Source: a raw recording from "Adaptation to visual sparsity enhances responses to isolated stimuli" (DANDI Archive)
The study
The authors image genetically targeted neurons of the motion-vision pathways in the optic lobe of living, head-fixed flies viewing light and dark patterns, and ask how the neurons adapt to stimulus sparsity, that is, whether contrast changes are rare and isolated or dense.

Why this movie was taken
It is one of many recordings, not chosen for what it shows, and may be uneventful. Mi1 neurons (ON-pathway medulla cells) express GCaMP6f (brighter = more calcium; genotype listed as +;UASGC6f;R19F01) in a female 2-7 days old. One optic-lobe plane. Top: fluorescence. Bottom: change from each pixel's median in this clip (grey none, white brighter, black dimmer). The clip covers about 59 s, starting 5.0 min into a 10 min recording; 168 frames, each averaging 3 raw frames, about 0.36 s apart. Timing is approximate (raw rate inferred as 8.45 frames/s). Stimuli and their times are not recorded; no scale. Background was subtracted and the image smoothed, but motion and bleaching were not corrected for this clip. Speckle is photon noise; paired black and white edges may be tissue motion, and faint stripes stray stimulus light. Orientation may be rotated or mirrored.

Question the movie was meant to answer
How does calcium in Mi1 neurons change, where and when, while the fly views visual stimuli?

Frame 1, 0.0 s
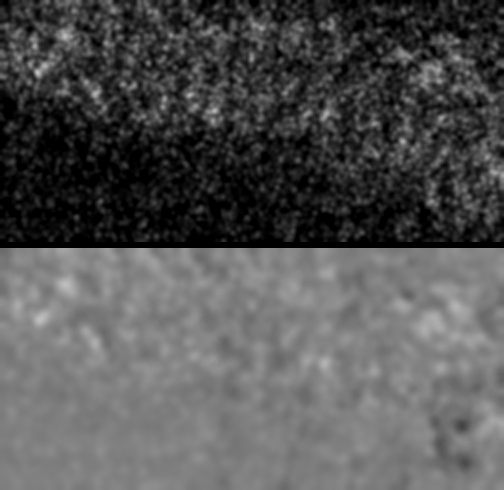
Mi1 neurons repeat once per column across the fly medulla, each carrying signals from one point in visual space. From other work, photoreceptors drive L1, which releases glutamate; a brightness increase quiets L1 and so disinhibits Mi1 through the glutamate-gated channel GluClα. GABA receptors also contribute, so ON responses do not rest on the L1 synapse alone (PMC6845231). Mi1 then depolarizes, calcium enters its arbors in layers M1, M5 and M9/10, and its probably cholinergic terminals excite the direction-selective T4 cells (PMC5435463). GCaMP6f reports that calcium with some lag and a slower decay, so near-simultaneous neighbours may blur together in time. The experiment asks whether a Mi1 response to a contrast step depends on how rare or crowded such steps are.

Here the Mi1 arbors form a broad, curved band of neuropil, probably one or more medulla layers cut obliquely, beside a dark region with little labelled tissue. The cells sit at low, uneven calcium: most of the band lies near its clip median, a few small patches on both flanks are modestly above it, and a cluster at one end of the band is below it. That mosaic could reflect columns seeing different local contrasts, but with photon noise this strong and possible tissue movement, a single frame cannot separate visual responses from baseline variation.

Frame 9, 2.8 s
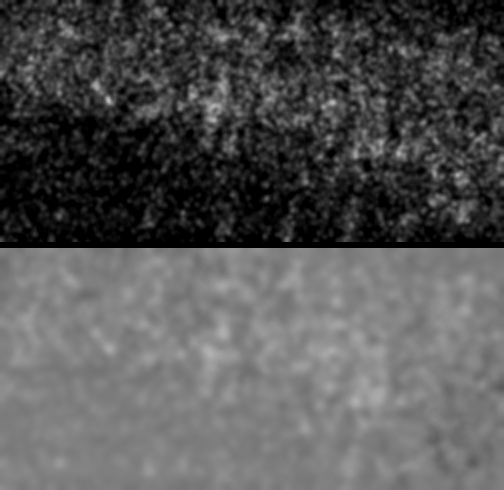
Mi1 cells in different parts of the band seem to be active at different times, as expected if each column follows its own patch of the visual scene. Arbors at the band's extreme end, beside the end cluster, brighten within about 0.4 s, and the cluster itself, below its median at the start, follows by 0.7 s. It stays patchily at or just above its median until about 1.8 s, then is well below it by 2.5 s. The early patches on both flanks fade almost at once. By 2.8 s the middle of the band, and the stretch between it and the cluster, are modestly above median while the cluster remains low.

The end cluster's rise lasts several frames, so it is more convincing than the single-frame rise in the middle. Local brightening that disinhibits those Mi1 cells, followed by calcium clearance, would probably produce it. Slight tissue movement could also contribute, because the bright spots shift within the cluster and the whole band is slightly displaced in the first two frames. With stimulus times unknown, neither a visual trigger nor adaptation can be assigned.

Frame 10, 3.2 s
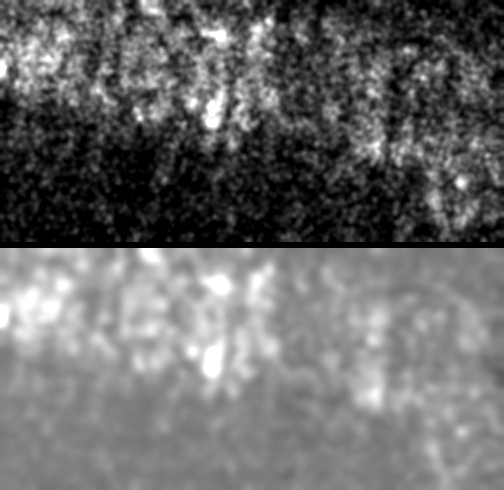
A large group of neighbouring Mi1 cells has raised its calcium together, the first strong, coordinated event in the clip. Within one frame interval (about 0.36 s), arbors from the flank opposite the end cluster through the middle of the band go from near median to about three times it. The rise reaches most of the band, but unevenly: between the middle and the end cluster it is only about one and a half times rest, apart from one separate strip that triples, and the cluster itself has doubled from the low level it had at 2.8 s. The brightest spots in the middle, and that strip, were already slightly raised at 2.8 s, so the weak rise I doubted then was probably the onset.

The likely cause is brightening over part of the visual field, which would disinhibit Mi1 in the matching columns. Raised strips running across the band with dimmer gaps fit column-by-column activation, though single cells cannot be resolved. Few dark partners accompany the bright patches, which argues against simple sideways movement, and uniform stray light, which would be removed with the background, could not pick out strips. A shift in depth remains possible.

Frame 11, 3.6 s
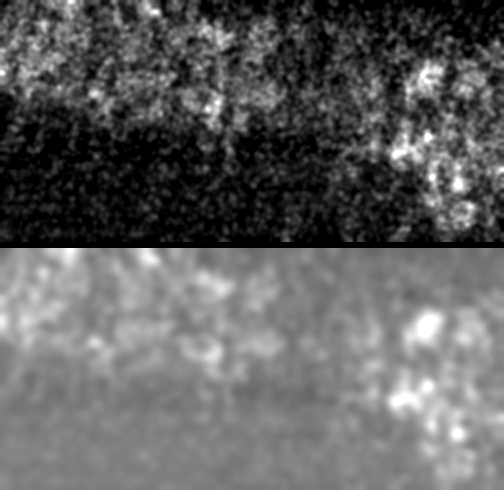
Mi1 calcium in the end cluster now reaches its peak, one frame interval after the flank-to-middle group, which is already falling back but stays at about twice its median. The cluster had started with the others: by 3.2 s it had made roughly half of its rise, so the two regions differ more in when they peak than in when they begin. The separate strip beside the cluster fades as the cluster rises.

Drive probably lasted longer, or arrived slightly later, in the cluster's columns, while calcium clears where the drive has passed. A moving edge could give that order, but the stretch between the middle and the strip responded only weakly and did not peak at an intermediate time, so separately timed local changes fit at least as well. Within the cluster, bright patches lie near both margins of the band with weaker signal between, perhaps arbors of the same columns in two medulla layers.

Opposite changes in the two regions make a uniform depth shift less likely than I allowed at 3.2 s, though tilting tissue could still contribute.

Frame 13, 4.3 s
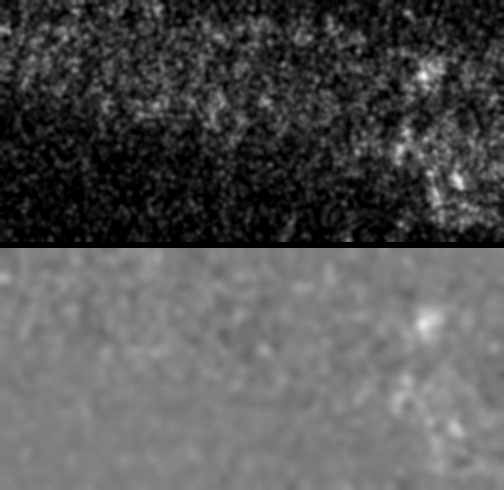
Mi1 cells in both active regions are clearing their calcium, and no new group of columns joins in. The flank-to-middle group, which peaked around 3.2 s, is only slightly above its median by 3.9 s and almost level by 4.3 s. The end cluster loses much of its signal by 3.9 s, then fades further, leaving a compact patch near one margin of the band clearly raised and weaker spots along the other.

Drive to these cells has probably weakened, either because the local brightening ended and L1 resumed releasing glutamate, or because Mi1 responds transiently even to lasting light. Pumps and buffers then remove calcium, with GCaMP6f's own decay adding to the tail. The cluster's spots outlast the middle's signal at a similar time after peak, perhaps because they peaked higher or were driven longer. They fade largely in place, which favours decaying calcium over tissue movement. Neither region falls clearly below its median, so there is no visible undershoot.

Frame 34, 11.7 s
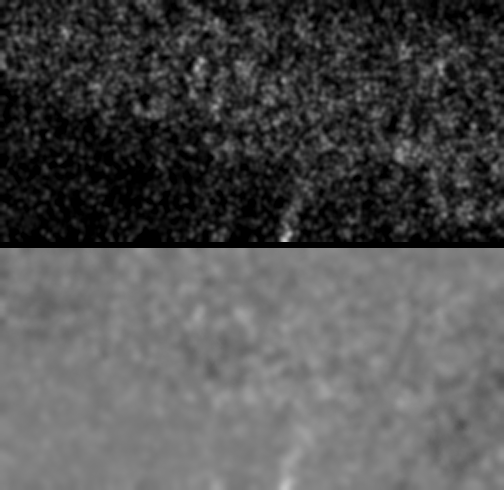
Mi1 calcium mostly returns to resting levels, and no band-wide response like that at 3.2 s follows. The end cluster subsides unevenly: the compact patch prominent at 4.3 s is gone by 5.7 s, while a curved rim at the cluster's tip is bright from 5.0 s. The rim returns to its median by about 7.1 s, brightens again from 7.8 to 8.5 s, and is at or below median by 9.2 s. Those Mi1 arbors may have been driven later than their neighbours, and then a second time, but dark marks beside the rim suggest that tissue movement contributes.

By 11.7 s much of the cluster is clearly below its median, which could mean renewed inhibition or a small shift of the tissue. Meanwhile a thin process beyond the band, faintly visible at 7.8 and 10.7 s, brightens, probably a Mi1 axon or neurite carrying calcium, or one moving into the plane. This corrects my "unlabelled" description: that region contains sparse labelled processes.

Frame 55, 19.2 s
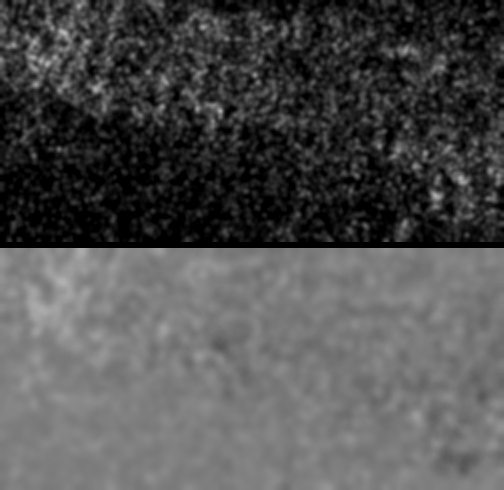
Mi1 cells stay near resting calcium until about 16.7 s, then respond in several places in turn. At 17.0 s arbors at the band's extreme end, beside the end cluster, brighten for about one frame. From 17.4 to 17.8 s a strip of arbors between the middle and the far flank rises along much of the band's depth, as one or a few neighbouring columns would. By 18.5 s it is level, and by 19.2 s columns farther out, at the flank end opposite the end cluster, are clearly raised. They were only faintly raised at 17.0–17.8 s and had dipped back in between.

Local brightening probably disinhibited these columns in succession. A feature moving across the eye could do this, but so could separate contrast changes. After its brief start the end cluster does not join in; by 18.5–18.8 s its tip has fallen to about half its median, through inhibition or, since it is so far down, a shift of the tissue.

The process bright at 11.7 s fades by 12.8 s, while similar thin processes appear beside it and near the cluster, at roughly repeating intervals. They are probably Mi1 axons of separate columns, seen intermittently as calcium or depth varies.

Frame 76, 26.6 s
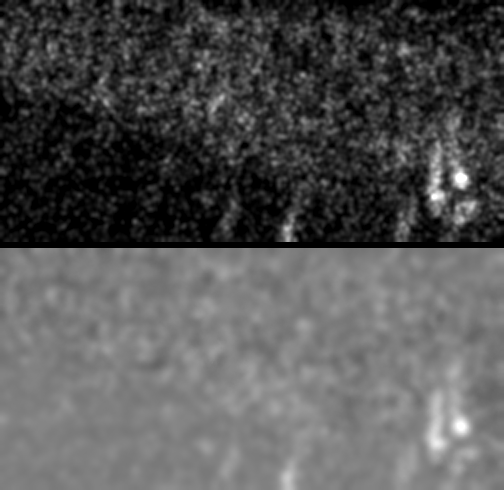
A few Mi1 processes in the end cluster now carry strong calcium signals while nearly all other columns rest. The far-flank response peaks at 19.5 s at about twice its median and is almost gone by 20.6 s, consistent with brief drive followed by clearance. In the cluster, part of the tip's rim brightens briefly at 21.3 s, and a compact spot starts rising by 22.4 s. The spot and an adjacent elongated process are far above median at 24.1 s, strongest at about 24.8 s, weaker at 25.6 s and strong again at 26.6 s. Two bouts of drive, each disinhibiting one or a few columns, would explain this, but spontaneous activity is possible.

The same spots were faintly visible at 19.2 s and brighten largely in place, which favours calcium over sideways movement. Depth is harder to exclude. Two thin processes beyond the band, probably axons, are both above their earlier levels through this period: the one nearest the cluster stays bright throughout, while the other is clear at 22.7, 25.6 and 26.6 s but weaker at 24.1 s. The shared rise could mean axons of active columns, or a plane that now passes through axons and cluster alike.

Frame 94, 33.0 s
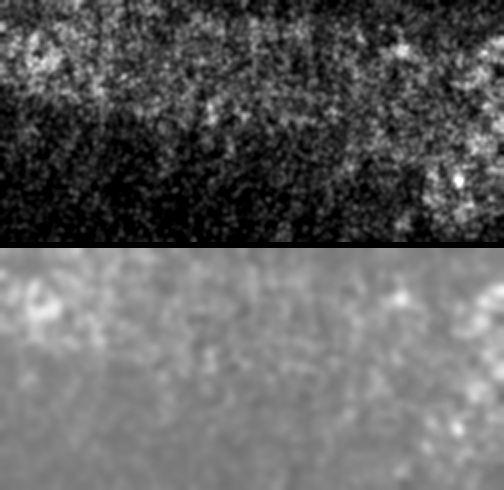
Mi1 cells over most of the band are now active together, strongly at both ends and weakly in the middle, which rises to about one and a half times rest. The end cluster's second bout persists at 27.7 s, fades by 28.8 s and is at or slightly below median by 29.8 s, as expected when drive ends and calcium is cleared. At 29.8 s a patch between the middle and the cluster is briefly raised. From 30.2 s the cluster recovers and stays moderately raised up to 33.0 s, while arbors at the band's extreme end brighten at 30.5–30.9 s and subside by 31.6 s; two thin processes in the middle are modestly raised at 30.9 s.

The broad rise begins at 32.7 s. By 33.0 s far-flank columns exceed twice their median, and the extreme end, a cluster spot and an isolated spot near the band's opposite margin are bright. Brightening over much of the visual field, uneven from point to point, would probably disinhibit these columns, and a single moving edge fits poorly. One thin process beyond the band has been dim since 29.1 s while another near the cluster remains, so a change of plane does not coincide with this rise, though it cannot be excluded. The recurring cluster spot favours repeated drive to the same cells, but without stimulus times its changing strength cannot be called adaptation.

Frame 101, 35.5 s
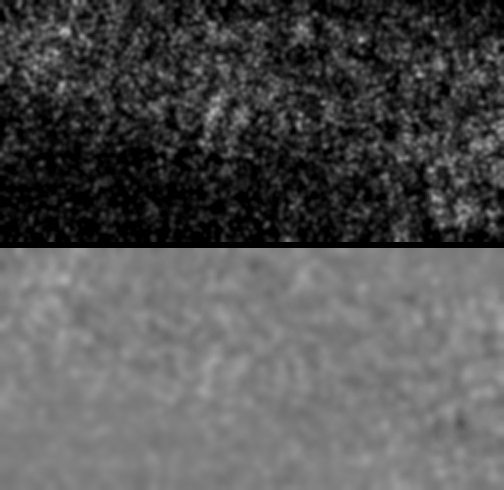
Mi1 calcium stays raised longest in the far-flank columns, then nearly the whole band returns to rest. The extreme end drops sharply within one frame interval of 33.0 s, partly recovers at 33.7–34.1 s, then fades. The cluster keeps bright spots to 33.7 s, but parts of it are below median by 34.8 s, consistent with lost drive and calcium clearance or with tissue shift. Far-flank arbors dim to a diffuse rise at 33.4–33.7 s, are strongest as a ring-shaped group at 34.1–34.4 s, at about three times their median, and are close to it by 35.5 s. The strip between the middle and the flank is raised throughout, to about twice its median at 34.4 s.

At 33.4 and 33.7 s faint stray light crosses the field in horizontal steps, adding a few units to the band in the second of these frames, so part of the rise at 33.7 s is not calcium. Such light may mark a change in the fly's display, though its time and kind are not recorded. The ring and the distant isolated spot dim and return together at 34.1 s, so either these columns share two bouts of drive or the tissue moves in depth and back; sideways displacement stays very small. The far flank's lasting signal, well above any stray light, probably includes real calcium.

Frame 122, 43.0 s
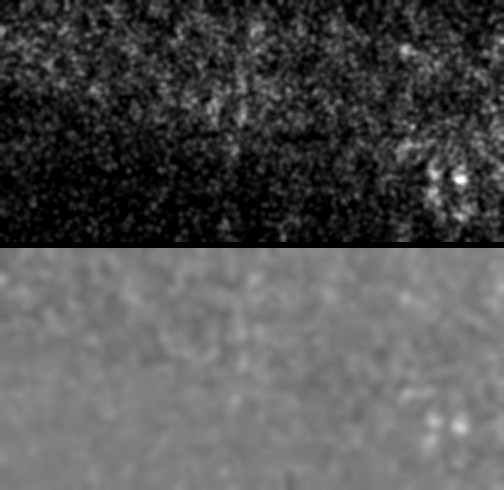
Mi1 processes in the end cluster go through two successive bouts of raised calcium, while most of the band stays near rest. At 36.9 s the cluster is at or slightly below median. By 38.0 s the rim at its tip is raised, alongside a short strip in the middle. The strip is gone at 39.1 s as signal spreads through the cluster, and the bout peaks at 39.4 s, when the compact spot and the neighbouring elongated process stand at nearly twice their medians. By 40.5 s most of this has faded. The same pair, already active at 24.1 s, brightens again at 41.9 s, dips at 42.2 s, when the middle strip is briefly raised instead, and recovers by 42.6–43.0 s.

Local brightening probably disinhibited adjacent columns, or different arbors of the same few cells, at different times. The spot stays in the same place throughout, so sideways movement explains little. Axon-like processes beyond the band are clearest at 39.1 and 41.9–42.2 s, close to both cluster peaks, but weaken by 43.0 s while the spot stays bright. Shared activity or a shifting plane could give that partial match. Repeated activation of these arbors still cannot be linked to stimuli or adaptation.

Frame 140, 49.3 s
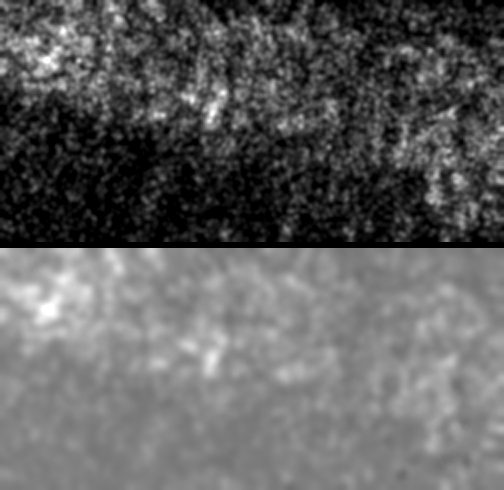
Mi1 cells across much of the band raise calcium together, with a reach similar to that at 33.0 s. Between 48.6 and 49.3 s the far-flank columns go from near median to almost three times it, passing through a weaker rise at 49.0 s; a short strip beside the middle brightens, and weaker signal spreads toward the end cluster. Widespread brightening would probably disinhibit many columns at once, with the far flank driven hardest or earliest. The stretch between the middle and the cluster joins weakly, as it did at 3.2 s. Uniform stray light is unlikely, since it would be removed with the background, but a depth shift could add to the rise.

Before this, the end cluster's bout faded by 45.1 s, and a spot there returned by 46.2 s, followed by wider cluster signal at 47.2 s. By 48.3 s parts of the cluster were below median while a patch beside it was raised, a pairing that suggests tissue movement. The strip was also briefly raised at 45.8–46.2 s in about the same place, so those arbors were probably driven twice.

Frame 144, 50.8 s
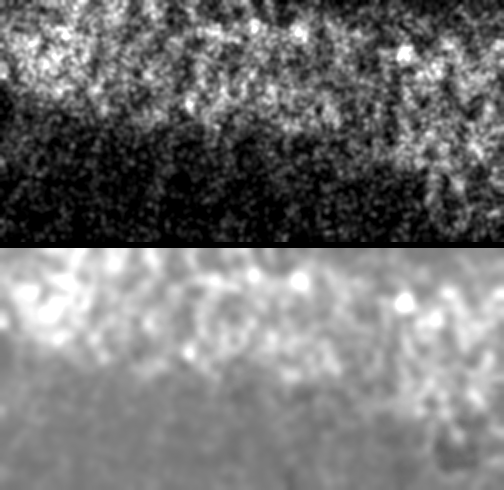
Mi1 cells along nearly the whole band now have raised calcium, the most extensive response so far, after an interrupted build-up. By 49.7 s the end cluster joins the far flank and middle. All regions dim together at 50.1 s, partly recover in patches at 50.4 s, then rise strongly at 50.8 s. The far flank is highest, at nearly four times its median, but the middle and the stretch between it and the cluster also exceed three times theirs, so relative to rest the response is close to uniform outside the cluster's tip. Compact bright spots stand out near the band's outer margin.

Widespread or full-field brightening would probably disinhibit Mi1 cells in many columns together; two closely spaced bouts could explain the dip. However, the whole band shifts slightly as the dip begins, the strip beside the middle disappears at 50.1 s and returns in place at 50.4 s, and the cluster's tip becomes darker than its median. Tissue movement therefore probably shapes the dip and the dark tip. It explains the climb to 50.8 s less well, because the band keeps the same displacement from 50.4 s while its signal grows by about half. This broad rise weakens the far-flank lead I suggested at 49.3 s as evidence for stimulus order.

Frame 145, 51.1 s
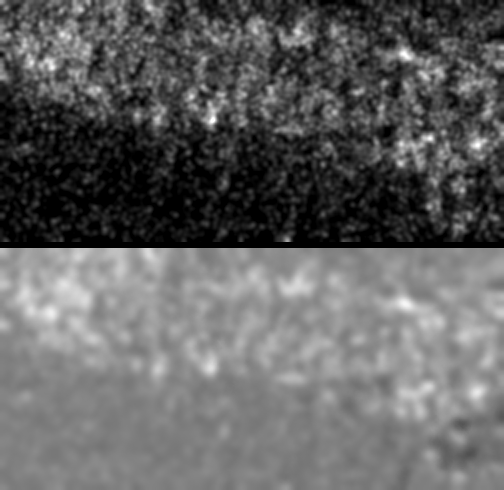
Mi1 calcium is falling along the whole band within one frame interval of the broad peak, so the strong drive at 50.8 s was probably brief. Far flank, middle, intermediate stretch and end cluster each lose about half of their rise, yet all remain well above rest: the far flank is still the largest raised area, and the middle still has about twice its median. Arbors near the margin facing the sparsely labelled region, beside the cluster, hold almost all of their signal. Inhibition has probably resumed, or the Mi1 response to light is transient, and calcium is being cleared. Such a shared fractional fall in about 0.36 s is fast but plausible for GCaMP6f.

The band keeps the displacement it had at the peak, and the compact spot beside the cluster dims in place, so sideways movement is unlikely to cause the decline. Along the inner margin of the middle, however, one spot fades as others appear nearby, and the cluster's tip stays below its median, so a change of depth may still contribute. One decline cannot show adaptation.

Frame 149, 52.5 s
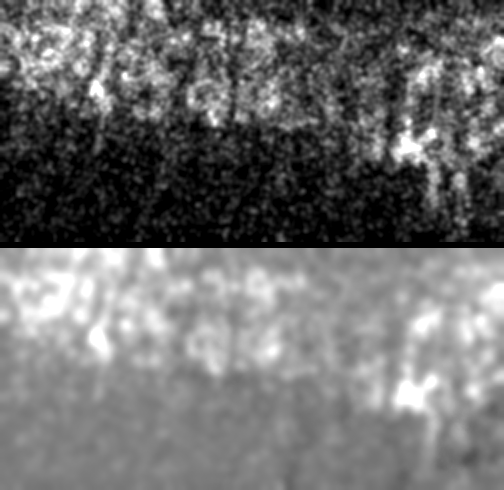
Mi1 cells go on clearing calcium from the broad peak, then many are driven again. Most of the band sinks by 51.8 s, to about one and a half times rest in the far flank and middle and nearer to median between middle and cluster. At 52.2 s all of these roughly double their resting level, and by 52.5 s the far flank and end cluster are strongly raised. The middle climbs a little further, while the stretch between middle and cluster stays at the level it had at 52.2 s. Another widespread brightening probably disinhibited these columns.

Calcium now outlines individual processes. In the cluster, a very bright patch at the margin facing the sparsely labelled region joins a strand running across the band and an axon-like process leaving it; a far-flank spot has similar thin extensions. These are probably Mi1 arbors and axons of single columns, filling with calcium together. The cluster patch was already dimly visible in place, favouring real calcium, but the sudden sharpness suggests that a return toward focus also contributes. The cluster's tip, below median until 52.2 s, only recovers to about its median.

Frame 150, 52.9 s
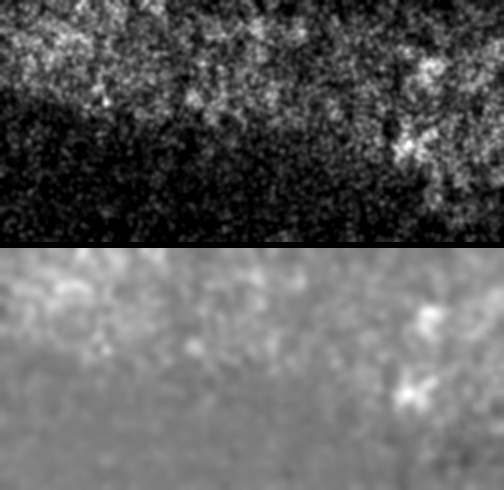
Mi1 calcium falls along most of the band within one frame interval, so the broad activation at 52.5 s was brief, like the one at 50.8 s. The far flank and the middle each lose about half of their rise, leaving the far flank diffusely at about twice its median and the middle at somewhat over one and a half times; the far flank's bright spot shrinks to a small remnant. Drive has probably ended as inhibition resumes, or the response to light is transient, leaving calcium to be cleared.

The end cluster holds on best: the patch facing the sparsely labelled region and a second one across the band stay clearly raised in place, while the strand between them fades. These may be arbors of the same columns in two medulla layers, which would favour real calcium there. However, the far-flank extensions vanish and the cluster's axon-like processes nearly do, as fine detail blurs across the band. Sideways displacement hardly changes, so if movement exaggerated the peak at 52.5 s and now exaggerates the fall, it was a brief change of focus.

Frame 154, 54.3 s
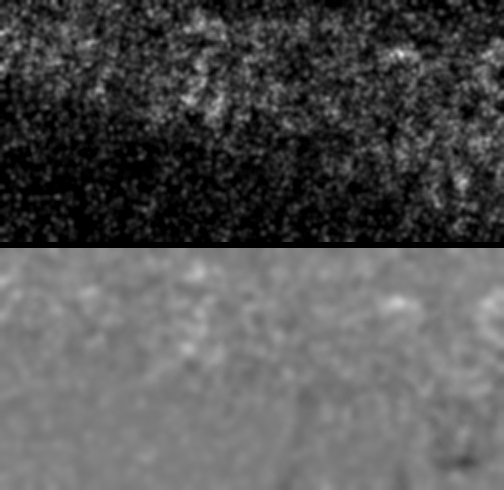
Mi1 cells finish clearing most of the calcium from the broad activation, and by 54.0 s much of the band is close to its median. The far flank falls to about one and a half times rest by 53.2 s and levels off slightly above median. The end-cluster patch facing the sparsely labelled region also loses most of its signal in that frame interval, while arbors at the band's extreme end stay raised throughout, perhaps because they were driven later. Renewed inhibition, or a transient Mi1 response, would explain the loss of drive. The patch's drop is steep, but the far flank falls almost as fast in the same interval, and a related sensor halves in under 0.3 s in fly visual neurons (jGCaMP7f, PMC10060165). Calcium clearance can therefore account for most of it, with a plane shift as a possible addition.

At 54.3 s a narrow strip of arbors between the middle and the far flank is modestly raised across the band's depth, probably one or two weakly driven columns. A spot near the outer margin beside the cluster persists from 53.6 s. The cluster's tip remains below median, through inhibition or displacement.

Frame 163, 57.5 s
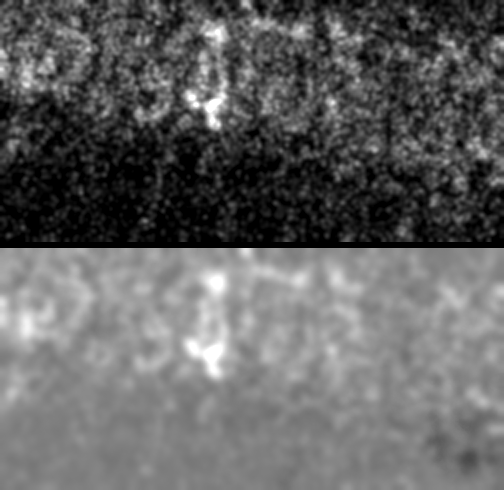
Mi1 cells along nearly the whole band raise calcium again, most strongly in one or a few neighbouring columns between the middle and the far flank. The modest strip at 54.3 s fades by 55.7 s, the extreme end stays weakly raised to about 55.0 s, and only weak, local fluctuations follow until the strip reappears at 57.2 s. By 57.5 s it is far above median: bright arbors near both margins of the band are joined by thin strands. This is probably a Mi1 column's arbors in two medulla layers with its connecting axon, though two adjacent columns could look similar. In the same frame interval far-flank columns, the middle and the stretch beyond it all reach about twice rest, and the upper part of the cluster about one and a half times.

The inner-margin spots match those at 54.3 s, so the same cells were probably driven twice. Widespread brightening that disinhibits many columns unequally would explain the rest. Few dark partners accompany the strip, favouring calcium over sideways movement, but its sudden sharpness allows some focus shift. The cluster's tip stays well below median, perhaps displaced rather than inhibited for so long.

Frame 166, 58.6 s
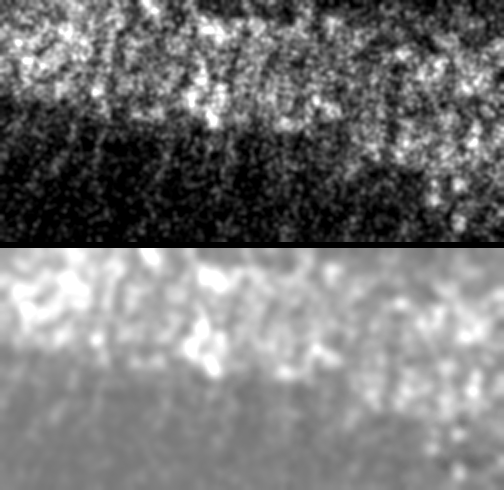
Mi1 cells along nearly the whole band raise calcium together at 58.6 s, the strongest band-wide response in the clip so far, after activity had shifted and then ebbed. At 57.9 s the strip between the middle and far flank is already dimming while the far flank rises further and end-cluster arbors brighten. By 58.2 s the strip and far flank have weakened, while cluster spots hold on. Within the next frame interval the far flank becomes strongest, at nearly four times its median, the strip returns in place, and the middle and its neighbouring stretch triple.

Widespread brightening probably disinhibited many columns at once, as I proposed for 50.8 and 52.5 s. Several thin, spaced processes beyond the band, probably axons of separate columns, sharpen at the same moment, and the whole band shifts slightly, as it did at 50.1 s. A change of position or focus may therefore exaggerate the rise, but it is too small sideways to create it. Small bright spots now sit beside dark patches in the cluster's tip, supporting displacement there. Without stimulus times, these repeated broad responses cannot reveal adaptation.

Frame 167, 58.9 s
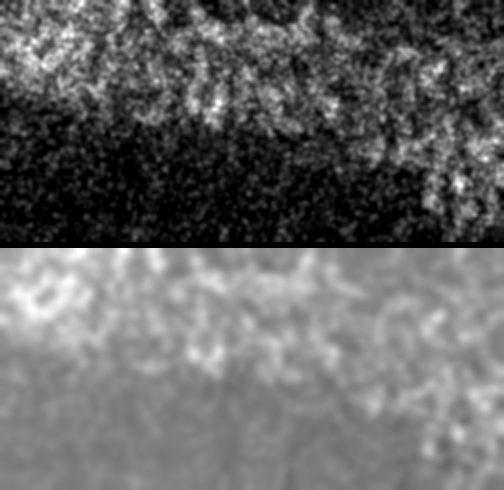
Mi1 cells along most of the band begin losing calcium within one frame interval of the broad peak at 58.6 s, but every region stays above its median, so clearance is only partial so far. The strip between the middle and far flank dims in place at both margins, and the cluster's spots near the outer margin weaken. The far flank holds most, keeping over three quarters of its rise as a ring of arbors around a dimmer centre. Drive has probably eased as inhibition returns or the Mi1 response adapts within the step, with pumps and GCaMP6f's decay setting the tail.

The cluster's tip behaves differently: two spots persist in place while signal spreads among them, perhaps because columns there were driven later. However, a third spot appears displaced, dark patches remain alongside, and the axon-like processes beyond the band have vanished. The band as a whole keeps its sideways position, so the plane has probably shifted in depth, exaggerating both the loss elsewhere and the gain at the tip.

